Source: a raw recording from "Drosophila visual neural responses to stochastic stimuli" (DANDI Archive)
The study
The authors image neurons of the motion-detection circuit in the optic lobe of living Drosophila viewing visual stimuli, and alter ion channel expression in single cell types to ask how the timing of excitatory and inhibitory inputs relates to the speed tuning of motion detection. Mi1 is an excitatory medulla input to T4, the direction-selective cells for moving light edges.

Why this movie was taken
It is one of many recordings made to measure responses of individual cell types with and without manipulations; this female is a control with no manipulation listed (Mi1_GC6f). Mi1 neurons express GCaMP6f (brighter when calcium rises), imaged by two-photon microscopy at 930 nm. One greyscale fluorescence panel; no structures are labelled. The clip is an excerpt (raw frames 7965-8744 of 11576), four raw frames averaged per movie frame, about 0.31 s apart, 0 to 59.69 s, assuming the stated 13 Hz (the series header says 3 Hz). What was shown, and when, is not stored. Fast changes are blurred by averaging. Contrast is fixed, with 1 px smoothing; frames appear already motion-corrected, so jumps or black margins can occur. Stripes or uniform flicker are probably stray stimulus light. Orientation and scale are unknown. The clip was not chosen for its content and may be uneventful.

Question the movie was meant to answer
Does calcium in control Mi1 neurons change during a visual stimulus session, and if so where and with what time course?

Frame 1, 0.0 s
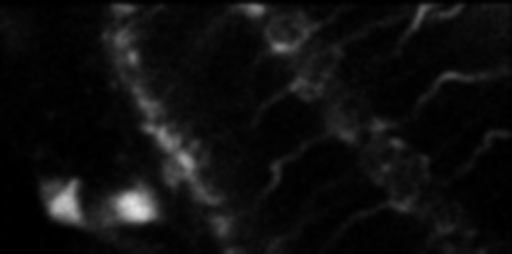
Mi1 neurons carry the light-increment signal through the fly's medulla, roughly one cell per visual column. In other work, light suppresses glutamate release from the lamina neuron L1, relieving inhibition of Mi1, though GABAergic inhibition also shapes Mi1's ON response [PMC6845231]. Mi1 then depolarizes, calcium rises, and its cholinergic terminals excite T4 dendrites in layer M10. Each Mi1 arborizes mainly in M1, M5 and M9/10, linked by a slender neurite. The recording asks whether and where calcium in these compartments changes during a visual session, giving a reference for channel manipulations that might alter Mi1's timing and, through it, T4's speed tuning.

Here, thin, winding neurites run between two arbor layers: a compact, beaded band and a fainter, looser one with ring-like arbors. Further neurites continue beyond the looser band, which suits M5, leaving the compact band as either M9/10 or M1. The two large, bright profiles outside the compact band could be Mi1 somata, which would favour M1, or other labelled cells.

GCaMP6f fluorescence is strongest in those profiles, moderate in the compact band and weak in the looser one. A single frame cannot separate resting calcium from indicator amount or neurite density, so this is a starting level, not evidence of a response.

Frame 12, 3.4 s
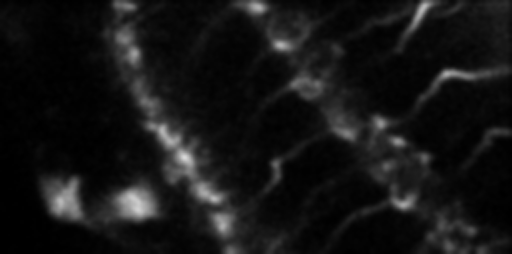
Mi1 calcium rises in both arbor layers, but not in every column at once. GCaMP6f already climbs by 2.5 s in the looser band's lowest arbors and the neurites beyond that band, then in the compact band between 2.8 and 3.4 s. By 3.4 s the lowest arbors are nearly three times their starting level and the compact band's lower end about double, while the middle of that band gains roughly a third and the upper ring-like arbor only a little. The large profiles stay level or dim slightly, so a uniform laser or detector gain cannot explain the rise; a small focus shift could contribute, since one profile changes shape a little.

The likely cause is depolarization opening voltage-gated calcium channels, perhaps after a light increment relieves L1's inhibition, although the stimulus is unknown. An earlier, larger rise in one group of columns fits local visual input. Somata often report such signals weakly in fly neurons, so quiet profiles remain compatible with Mi1 cell bodies.

Earlier, the lower compact band brightens weakly around 0.6 and 1.8 s and fades between. These may be smaller responses, but flicker cannot be excluded.

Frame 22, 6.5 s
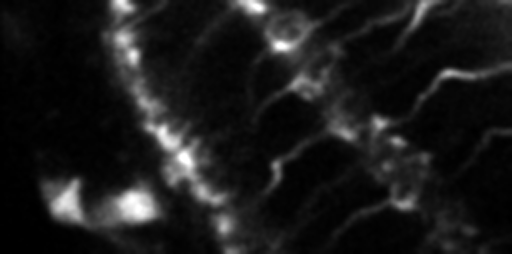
Mi1 calcium dips briefly, then steps up to a higher level across most columns. GCaMP6f dims in both layers by 4.0 s, jumps by nearly half at 4.3 s while the large profiles rise only slightly, and then fluctuates before climbing again to its brightest at 6.5 s, especially in the compact band and the upper ring-like arbors. The large profiles brighten by a third or more in that last climb, so gain, stray light or focus may share in it, but the upper compact band and upper ring gain more than they do. The 4.3 s jump is harder to explain that way and fits renewed depolarization and calcium entry.

The lowest arbors of the looser band, and the neurite beyond the band that leads toward them, do the opposite: they are about a third dimmer at 6.5 s than at 3.4 s. Uniform gain cannot produce this. Those columns also rose first, so their calcium probably peaked early and is already falling as it rises elsewhere, through different local input or faster adaptation. A slight tilt through the focal plane remains possible, because one large profile changes shape.

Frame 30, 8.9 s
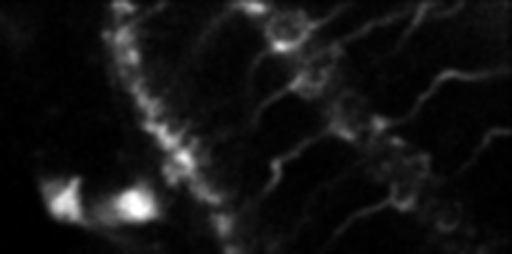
Mi1 calcium stays high until about 8.3 s, then falls together in both arbor layers by 8.9 s. The mean arbor signal loses about a third in 0.6 s, along the compact band, in the ring-like arbors and most strongly in the neurites beyond the looser band. The large profiles lose under a tenth, which argues against a shared loss of laser power or detector gain, although their brightest parts may be too close to display white to show a small drop. This strengthens the case for a real calcium signal in the arbors, after more than four seconds of raised level that began at 4.3 s.

A fall this quick fits calcium channels closing, followed by calcium clearance and indicator unbinding. A light decrement could drive it by raising L1's glutamate release and inhibiting Mi1, but the stimulus is unknown.

The fall is uneven rather than opposed: the lower end of the compact band, the lowest arbors and the thick neurites lose most, while the upper compact band and upper ring keep more of their signal. Columns may differ in when their input changed or in how fast they clear calcium.

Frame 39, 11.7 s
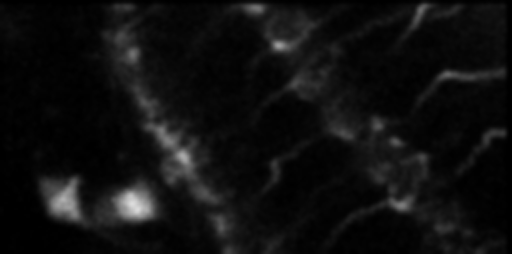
Mi1 calcium probably sinks further in most columns while one group begins to rise ahead of them. GCaMP6f recovers slightly at 9.2 s, dims in both arbor layers by 9.8-10.5 s, partly recovers around 10.8-11.1 s, then dims again, most clearly along the upper and middle compact band and in the upper ring-like arbor. The large profiles dim by over a quarter too, so loss of excitation or a focus change could explain part of the drop, and the fall cannot be read simply as falling calcium.

Meanwhile, the neurites beyond the looser band brighten from about 10.5 s, the lowest of them roughly doubling by 11.1 s, and the looser band's lowest arbors rise by about half. Uniform dimming cannot cause that. The same arbors and that lowest neurite, which appear to belong to the same columns, also rose early before the 3.4 s frame. Calcium rising there while it falls in neighbouring columns is therefore the better explanation, as local visual input would allow. The image edge shows a motion-correction shift, so some tilt of the tissue through the focal plane may add to it.

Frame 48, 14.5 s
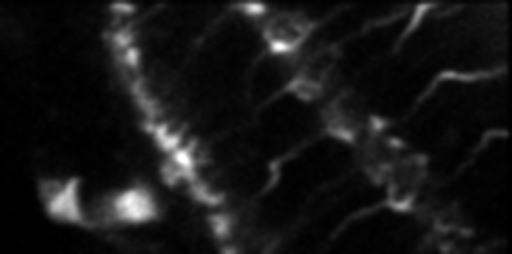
Mi1 calcium probably falls and then rises in two steps, with different arbors peaking at different times. GCaMP6f dims in both layers to a low at 12.3 s. By 12.9 s it recovers most clearly in the looser band's lower arbors, the neurites beyond them and the lower end of the compact band; the compact band's middle follows by 13.5 s. At 14.2 s the looser band and lower compact end dip again while that middle stretch stays fairly bright, then both layers brighten sharply by 14.5 s.

The large profiles gain only about a quarter while the arbor signal more than doubles, and they keep their shapes, as do the beaded arbors. Shared gain or focus shifts are therefore unlikely to explain all of this, though small movements may contribute. The columns that rise first are those that rose first before 3.4 s, and the sharp step comes about 10 s after the one at 4.3 s.

Repeated depolarization and recovery under changing light, with somewhat different input to each column, would fit. Stimulus timing is unknown, so an ON response cannot be assigned.

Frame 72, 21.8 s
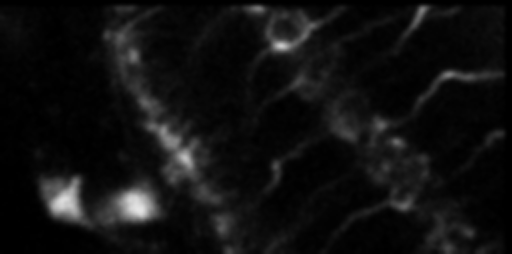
Mi1 arbor calcium stays raised with brief dips until 18.2 s, then falls in two phases. GCaMP6f is brightest at 18.2 s along the compact band and in the upper ring-like arbors. Both layers lose about a third within 0.6 s, by 18.8 s, most strongly at the compact band's lower end; after a small rebound the upper compact band and upper ring then sink slowly through 21.8 s. The large profiles dim by about a quarter, so a shared gain or focus change may contribute, but the arbors lose about half and keep their beaded outline.

The quick phase fits channels closing and GCaMP6f releasing calcium as the depolarization ends, about 10 s after the similar fall at 8.3-8.9 s. The slow tail outlasts the indicator's usual kinetics, so it probably reflects slowly fading depolarization or slow clearance in those columns.

The lowest arbors of the looser band also dip at 18.8 s, but from about 20.6 s they and the neurites beyond the band brighten again, nearly doubling by 21.2 s while the rest keep draining. These columns have risen early before, so column-specific input is the likelier cause, with some tissue movement possible.

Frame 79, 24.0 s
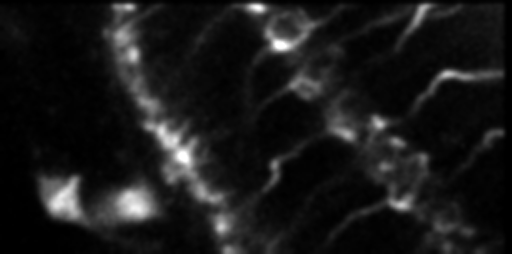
Mi1 calcium rises steeply across both arbor layers, after a clear earlier rise in one group of columns. GCaMP6f stays low along the compact band through 23.4 s, but the looser band's lowest arbors and the lowest neurite beyond it climb at 22.8 s and peak at 23.1 s, the neurite at nearly three times its lowest level. They dim by 23.4-23.7 s. Then the compact band, most ring-like arbors and the connecting neurites begin to climb at 23.7 s and jump by 24.0 s, about half again in one 0.3 s step.

The large profiles gain only some 15% in that step and the arbors hold their positions, making this one of the clearest cases against a shared gain change or tissue movement. A rise within about 0.6 s fits rapid calcium entry through voltage-gated channels. Relief from L1's inhibition by a light increment could trigger it, but the stimulus is unknown.

The lowest arbors gain less at 24.0 s because they have already peaked. This is the third sharp rise, after those at 4.3 and 14.5 s, and the spacing of about 10 s each time suggests a repeating drive.

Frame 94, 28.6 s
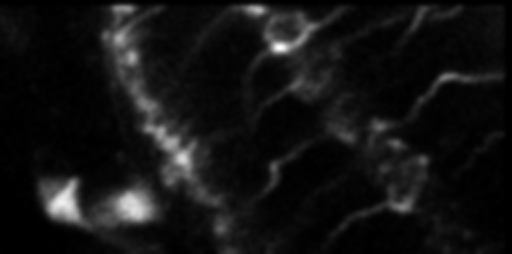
Mi1 calcium stays high for about four seconds with ripples, then drains abruptly, so the depolarization that began at 23.7 s makes a fluctuating plateau. GCaMP6f dips modestly by 25.5 s, returns at 25.8-26.2 s, peaks at 27.1 s clearly above the 24.0 s level, dips at 27.7 s and rebounds at 28.0 s. It then loses about a third within 0.6 s, to its lowest at 28.6 s. The large profiles follow these ripples only weakly and lose about a fifth in the final drop, so shared gain accounts for only part of it.

The quick fall fits calcium channels closing, then calcium clearance and indicator unbinding. It comes about 10 s after the fall at 18.2-18.8 s and 20 s after that at 8.3-8.9 s, as the rises also did, so Mi1 is probably following a repeating drive, with a raised phase of about four to five seconds. Stimulus timing is unknown.

The compact band's lower end and the looser band's lowest arbors lose most, and the lowest neurite beyond that band nearly vanishes while others persist. Those lowest arbors peaked before the others and have been declining through most of the plateau, as columns with earlier input would.

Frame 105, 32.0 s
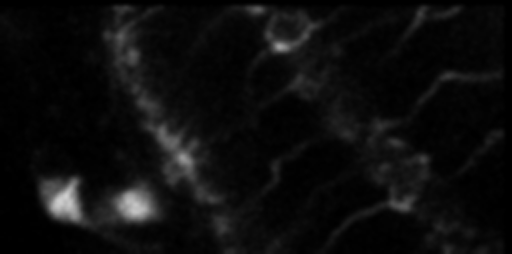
Mi1 arbor calcium reaches the bottom of its fall and then sinks slowly further, with no new rise like that at 24.0 s. GCaMP6f completes the quick drop by 28.9 s, recovers slightly around 30.2-30.5 s, then fades to a new low at 32.0 s, especially along the upper compact band and the upper ring-like arbor. The large profiles also brighten around 30.2 s and dim afterwards, so that small recovery is no secure calcium response, and shared gain or focus changes may contribute to the final loss.

Without strong depolarization, calcium would drift toward its resting level as pumps clear it. Weaker visual drive or renewed inhibition from L1 could both produce this, but the stimulus is unknown.

The neurite beyond the looser band that had nearly vanished returns by 30.8 s, and that band's lowest arbors roughly double from their 28.9 s low by 31.4 s while the others dim. The same columns rose ahead of the rest around 11 and 21 s, so early local input is a better explanation than chance tilt. One large profile also changes its outline, so some movement may add to it.

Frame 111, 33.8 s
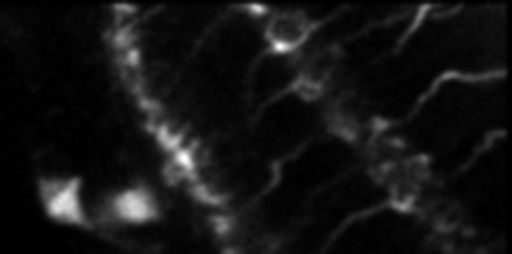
Mi1 calcium rises again in both arbor layers, ending the low phase that followed the 28.0-28.9 s fall. GCaMP6f stays low with only small fluctuations through 33.2 s, apart from a gradual climb in the looser band's lowest arbors, then jumps at 33.5 s and climbs further at 33.8 s. The compact band's middle brightens most strikingly, along with its lower end, the ring-like arbors and the neurites beyond the looser band. The arbor signal gains about 60% while the large profiles gain under a fifth, and the arbors keep their outlines, so shared gain or tissue movement is unlikely to explain most of the rise.

Layers and neurites of most columns brighten without a visible lag. Calcium diffusing between layers would probably be too slow, so depolarization probably spreads along each Mi1 cell and opens calcium channels locally, although 0.3 s averaging hides short delays. Renewed relief from L1's inhibition could drive this, but the stimulus is unknown.

The lowest arbors had already begun to rise and peak at 33.5 s, declining by 33.8 s as the others gain. The rise comes about 10 s after those at 14.5 and 24.0 s extended the spacing from 4.3 s, strengthening the case for a repeating drive.

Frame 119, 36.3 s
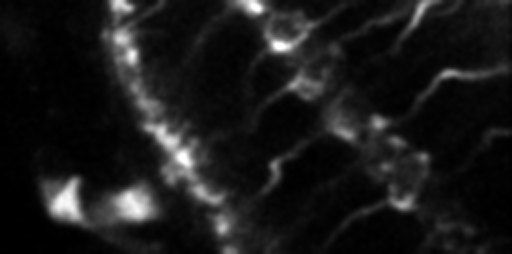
Mi1 calcium stays raised overall but dips briefly and recovers, so the rise at 33.5-33.8 s leads into a fluctuating plateau rather than a single transient. GCaMP6f dims in both arbor layers at 34.2 s, most at the compact band's lower end, and is restored by 34.8 s. It steps up again at 35.4 s, dips at 36.0 s, most at that lower end, then recovers by 36.3 s, when the upper compact band is also clearly brighter than at 33.8 s.

The large profiles barely follow the 34.2 s dip, so gain loss is unlikely to explain it. Repeated depolarization arriving before calcium is fully cleared could sustain this plateau, perhaps as changing light alters L1's inhibition, but the stimulus is unknown. The large profiles brighten by up to a fifth by 36.3 s, so part of the final gain may be shared.

The lowest neurite beyond the looser band fades while a connecting neurite between the layers brightens by more than half. That lowest neurite also faded in earlier raised phases, after an early peak, so its columns probably run ahead of the others; slight tilt through the focal plane may add to the difference.

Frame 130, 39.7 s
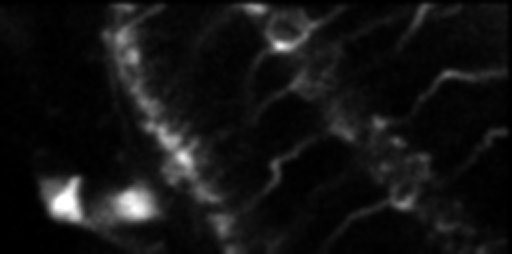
Mi1 calcium leaves the fluctuating plateau and falls in both arbor layers, after two brief recoveries. GCaMP6f dips by 36.9 s, recovers by 37.2-37.5 s, dips by 38.2 s and rebounds within about 0.3 s at 38.5 s. It then fades by about a third to 39.1 s, recovers slightly at 39.4 s and is lowest at 39.7 s. The large profiles dim slightly at 36.9 s, so part of that dip may be shared, but they stay as bright or brighter during the final fall, which argues against lost gain. This fall comes about 10 s after that at 28.0-28.9 s, as expected of a repeating drive.

The compact band's lower end swings most, as in earlier dips, while the middle keeps a bright spot. Those columns may receive stronger light changes, or clear calcium faster. The fall fits weakening depolarization followed by calcium clearance, perhaps as L1's inhibition returns, though the stimulus is unknown.

The lowest neurite beyond the looser band brightens at 38.5 s and, with the lowest arbors, holds that level as the other arbors dim. Earlier falls gave way to a rise in these same columns, so they may already be receiving new input, though the shifting image margin means slight movement may contribute.

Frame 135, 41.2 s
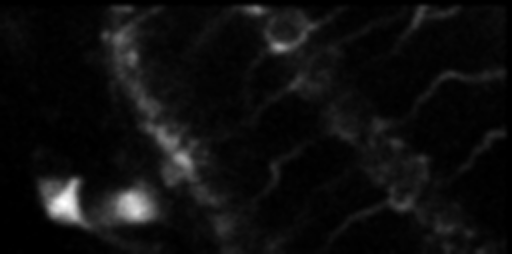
Mi1 calcium probably keeps falling in both arbor layers, extending the decline that followed the plateau. GCaMP6f changes little by 40.0 s, drops most clearly between 40.3 and 40.6 s, and is lowest around 40.9-41.2 s. The compact band's lower end almost disappears, while its middle keeps a weaker bright spot and the looser band's ring-like arbors fade to faint outlines.

The large profiles dim modestly too, so a shared loss of excitation or focus probably adds to the fall. The arbors lose proportionally more and hold their positions, which still favours less calcium entry as Mi1 depolarization weakens, with pumps then clearing the remainder. Returning inhibition from L1 could cause this, but the stimulus is unknown.

At 40.3 s, neurites beyond the looser band and its lowest arbors brighten briefly while the compact band's middle dims slightly. Uniform gain cannot produce that opposite change; a small depolarization in some columns could, but a single averaged frame cannot separate it from slight tissue tilt.

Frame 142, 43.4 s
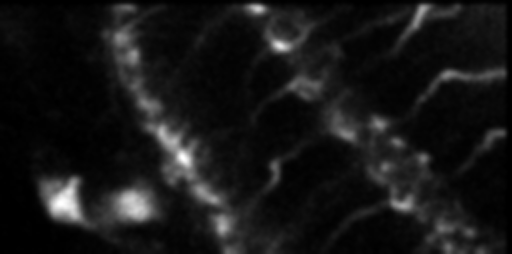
Mi1 calcium rises sharply across both arbor layers at the end of this interval, probably because a new depolarization reaches many columns almost together. A smaller rise comes first, strongest in one group of columns: at 41.5 s GCaMP6f nearly doubles in the looser band's lowest arbors and the lowest neurite beyond it, while the compact band's middle gains little. Both fade to a low level at 42.5-43.1 s. By 43.4 s, within a single 0.3 s step, the compact band, ring-like arbors and neurites are all much brighter, their mean signal up by about three quarters.

The large profiles brighten by less than a fifth and the arbors keep their positions, so shared gain or tissue movement explains little of the jump. Its speed fits calcium entering through voltage-gated channels in each compartment, perhaps as light relieves L1's inhibition, though the stimulus is unknown.

The compact band's lower end returns strongly, so its near-disappearance at 41.2 s was probably mostly low calcium rather than lost focus. The lowest arbors join the main step too, more than doubling. The jump comes about 10 s after that at 33.5 s, continuing the spacing of the earlier rises.

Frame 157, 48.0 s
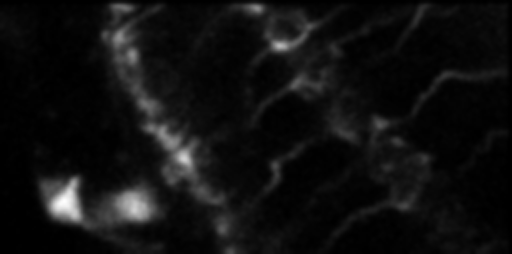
Mi1 calcium rises further, partly drains, recovers and falls again, so the 43.4 s depolarization opens another fluctuating raised phase. GCaMP6f reaches a second, higher level at 44.0 s, dims sharply in both arbor layers by 44.3 s, stays intermediate through 45.8 s and peaks again at 46.8 s. It then loses nearly half by 48.0 s, most steeply at the compact band's lower end and in the ring-like arbors. The large profiles drift within about a tenth, so shared gain explains little of this.

The sequence is the fifth of its kind: sharp rises at 4.3, 14.5, 24.0, 33.5 and 43.4 s, each followed by four to five seconds of raised, rippling calcium and a fall, set a cycle of about 10 s. Mi1 is therefore probably following a repeating stimulus. In other work, 5 s full-field flashes raise Mi1 calcium at light onset to a peak and then a plateau [PMC6845231], and alternation at that pace would suit this rhythm, although what was shown here is unknown.

The looser band's lowest arbors and the lowest neurite beyond it fade earlier, recover only partly at 46.8 s and are nearly gone by 48.0 s, again ahead of the other columns.

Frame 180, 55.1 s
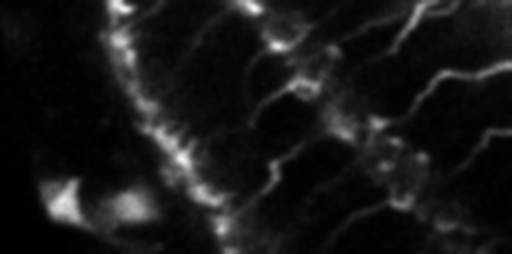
Mi1 calcium rebounds briefly, drains to a low in both arbor layers, then recovers in stages to one of its strongest rises. GCaMP6f brightens by about half from 48.0 to 48.6 s, is back by 49.2 s, and sinks to lows at 51.7 and 53.2 s. Around 52.0-52.9 s the neurites beyond the looser band, that band's lowest arbors and the compact band's lower end brighten, while the compact band's middle and top stay low. Both layers jump at 53.5 s, fall back partly by 53.8 s and climb to a high level at 55.1 s. The large profiles end dimmer than at 48.0 s, so shared gain cannot explain this rise.

The 53.5 s jump follows that at 43.4 s by about 10 s, continuing the earlier spacing, so a repeating stimulus is the likeliest driver. The early rise of the lowest arbors and their neurite also preceded the rises at 3.4-4.3, 14.5, 24.0, 33.5 and 43.4 s. A lead that recurs every cycle in the same arbors and neurite points to column-specific input or faster adaptation there rather than chance tilt, although movement locked to the stimulus remains possible. Light relieving L1's inhibition in those columns first would fit, but stimulus timing is unknown.

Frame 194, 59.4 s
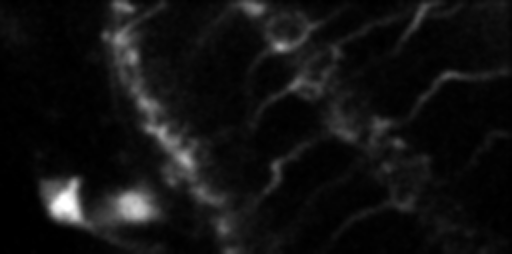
Mi1 calcium peaks, partly drains, recovers and then falls in both arbor layers, so the strong depolarization at 55.1 s is not sustained. GCaMP6f brightens further in both layers by 55.7 s and dims through 56.6-57.2 s, first at the compact band's lower end while the middle stays bright, with a small recovery at 56.9 s. It rebounds at 57.8 s, loses about a third by 58.5 s and fades to a low by 59.4 s. The large profiles end brighter than at 55.1 s as the arbors and most neurites dim, so lost gain cannot explain the fall.

The raised phase ends about 10 s after that of the previous cycle began to fail, as in every earlier cycle, and its ripples resemble those of 36.3-39.7 s, two cycles before. A repeating stimulus is therefore the likeliest driver, with light changes altering L1's inhibition of each column's Mi1, though stimulus records are missing. The final decline, steep for 0.6 s and then slower, fits weakening depolarization followed by calcium clearance.

The looser band's lowest arbors and lowest neurite fade first and fall to a minimum by 59.4 s, so the columns that rose ahead of the rest also decline ahead of them.

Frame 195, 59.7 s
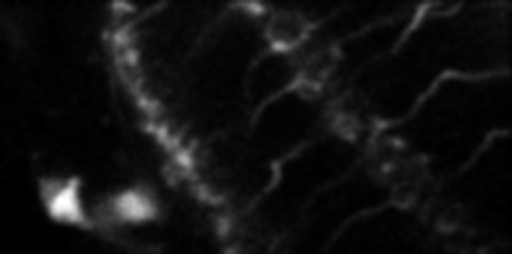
Mi1 calcium probably rises in a few columns while it keeps draining in the rest. GCaMP6f brightens by about a third within one 0.3 s step in the lowest neurite beyond the looser band and in that band's lowest arbors, as the compact band and upper ring-like arbor dim slightly. The large profiles change little, and no uniform gain change could produce opposite shifts.

The same columns began to rise while the others were low or falling around 11, 21, 31, 40-41 and 52 s, so this small change looks like the start of another early rise. Light reaching those columns at a different time, locally relieving L1's inhibition, would fit. However, a fly movement locked to the stimulus could also recur, one large profile alters slightly in shape, and a single frame is weak evidence.

The excerpt ends with most arbors low. Control Mi1 calcium probably did change repeatedly, in both layers and the neurites, in a cycle of about 10 s. It rises within about 0.3-0.6 s at its fastest, stays raised with ripples for four to five seconds, and falls by about a third in 0.6 s followed by a slower tail. Without stimulus records no response latency can be measured.

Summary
Mi1 neurons relay light increments through the medulla. In other work, light reduces L1's glutamate release and its inhibition of Mi1, with GABAergic inhibition also contributing [PMC6845231]; Mi1 depolarizes, its calcium rises and its cholinergic terminals excite T4. Here, Mi1 arbors in two layers (the looser one probably M5, the compact one M9/10 or M1) and many neurites brighten and dim in a cycle of about 10 s.

Six cycles appear. Calcium steps up at about 4.3, 14.5, 24.0, 33.5, 43.4 and 53.5 s, the last reaching its high level by 55.1 s. Each time it stays raised with ripples for roughly four to five seconds, then falls near 8.6, 18.5, 28.5, 39, 47-48 and 58.5 s. Arbor fluorescence changes two- to three-fold between lows and highs. The fastest rises take 0.3-0.6 s; falls lose about a third in 0.6 s, then tail off. The looser band's lowest arbors and the neurite leading to them peak first, near 3.4, 13.5, 23.1, 33.5, 43.5 and 53.2 s, about 3 s before the other columns. The large profiles, possibly somata, follow much more weakly. Slow, opposite drifts in the two profiles suggest gradual tilt or focus drift.

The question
The movie answers partly. Calcium in control Mi1 very probably changes, in both arbor layers and the neurites, with a cycle of about 10 s. The low frame at 32.0 s against 43.4 s shows this best, as do the steps at 23.7-24.0 and 43.1-43.4 s, when arbors brighten far more than the large profiles. Frames at 14.5 and 59.7 s show another high and a mostly low state. Two other control flies show cycles of about the same length, one alternating between roughly 5 s high and 5 s low, so a repeating visual stimulus is the likeliest driver.

Without stimulus records, no change can be assigned to light on or off, and latency cannot be measured. Averaging blurs the fastest kinetics, and all times assume 13 Hz; the round 10 s cycle makes that plausible, but if the header's 3 Hz is right, times lengthen about fourfold. One control fly says nothing about manipulations.

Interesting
1. Mi1 activity repeats every 10 s or so, with a raised phase of about half a cycle and ripples that partly recur. This resembles following of 5 s light and dark periods, which other work has used as full-field flashes [PMC6845231]. Confidence is high for the cycle and moderate for the cause. Stimulus records would test it.

2. One group of columns, seen in the looser layer's lowest arbors and their neurite, peaks about 3 s ahead of the rest in every cycle, while the compact layer's lower end swings most. This could mean different receptive-field input or faster adaptation. Confidence is moderate: the lead remains when small sideways movement is allowed for, but focus changes locked to the stimulus cannot be excluded. Mapping receptive fields with a calcium-insensitive red reference would separate these.

3. The large profiles cycle at only about a third of the arbors' amplitude and peak slightly later. If they are Mi1 somata, calcium entry may be largely confined to the neurites and arbors, with a small delayed signal in the cell body. Confidence is low, since their identity is unproven and out-of-focus arbor light could contribute. Tracing their neurites, reading raw intensities and imaging voltage in both compartments would test it.

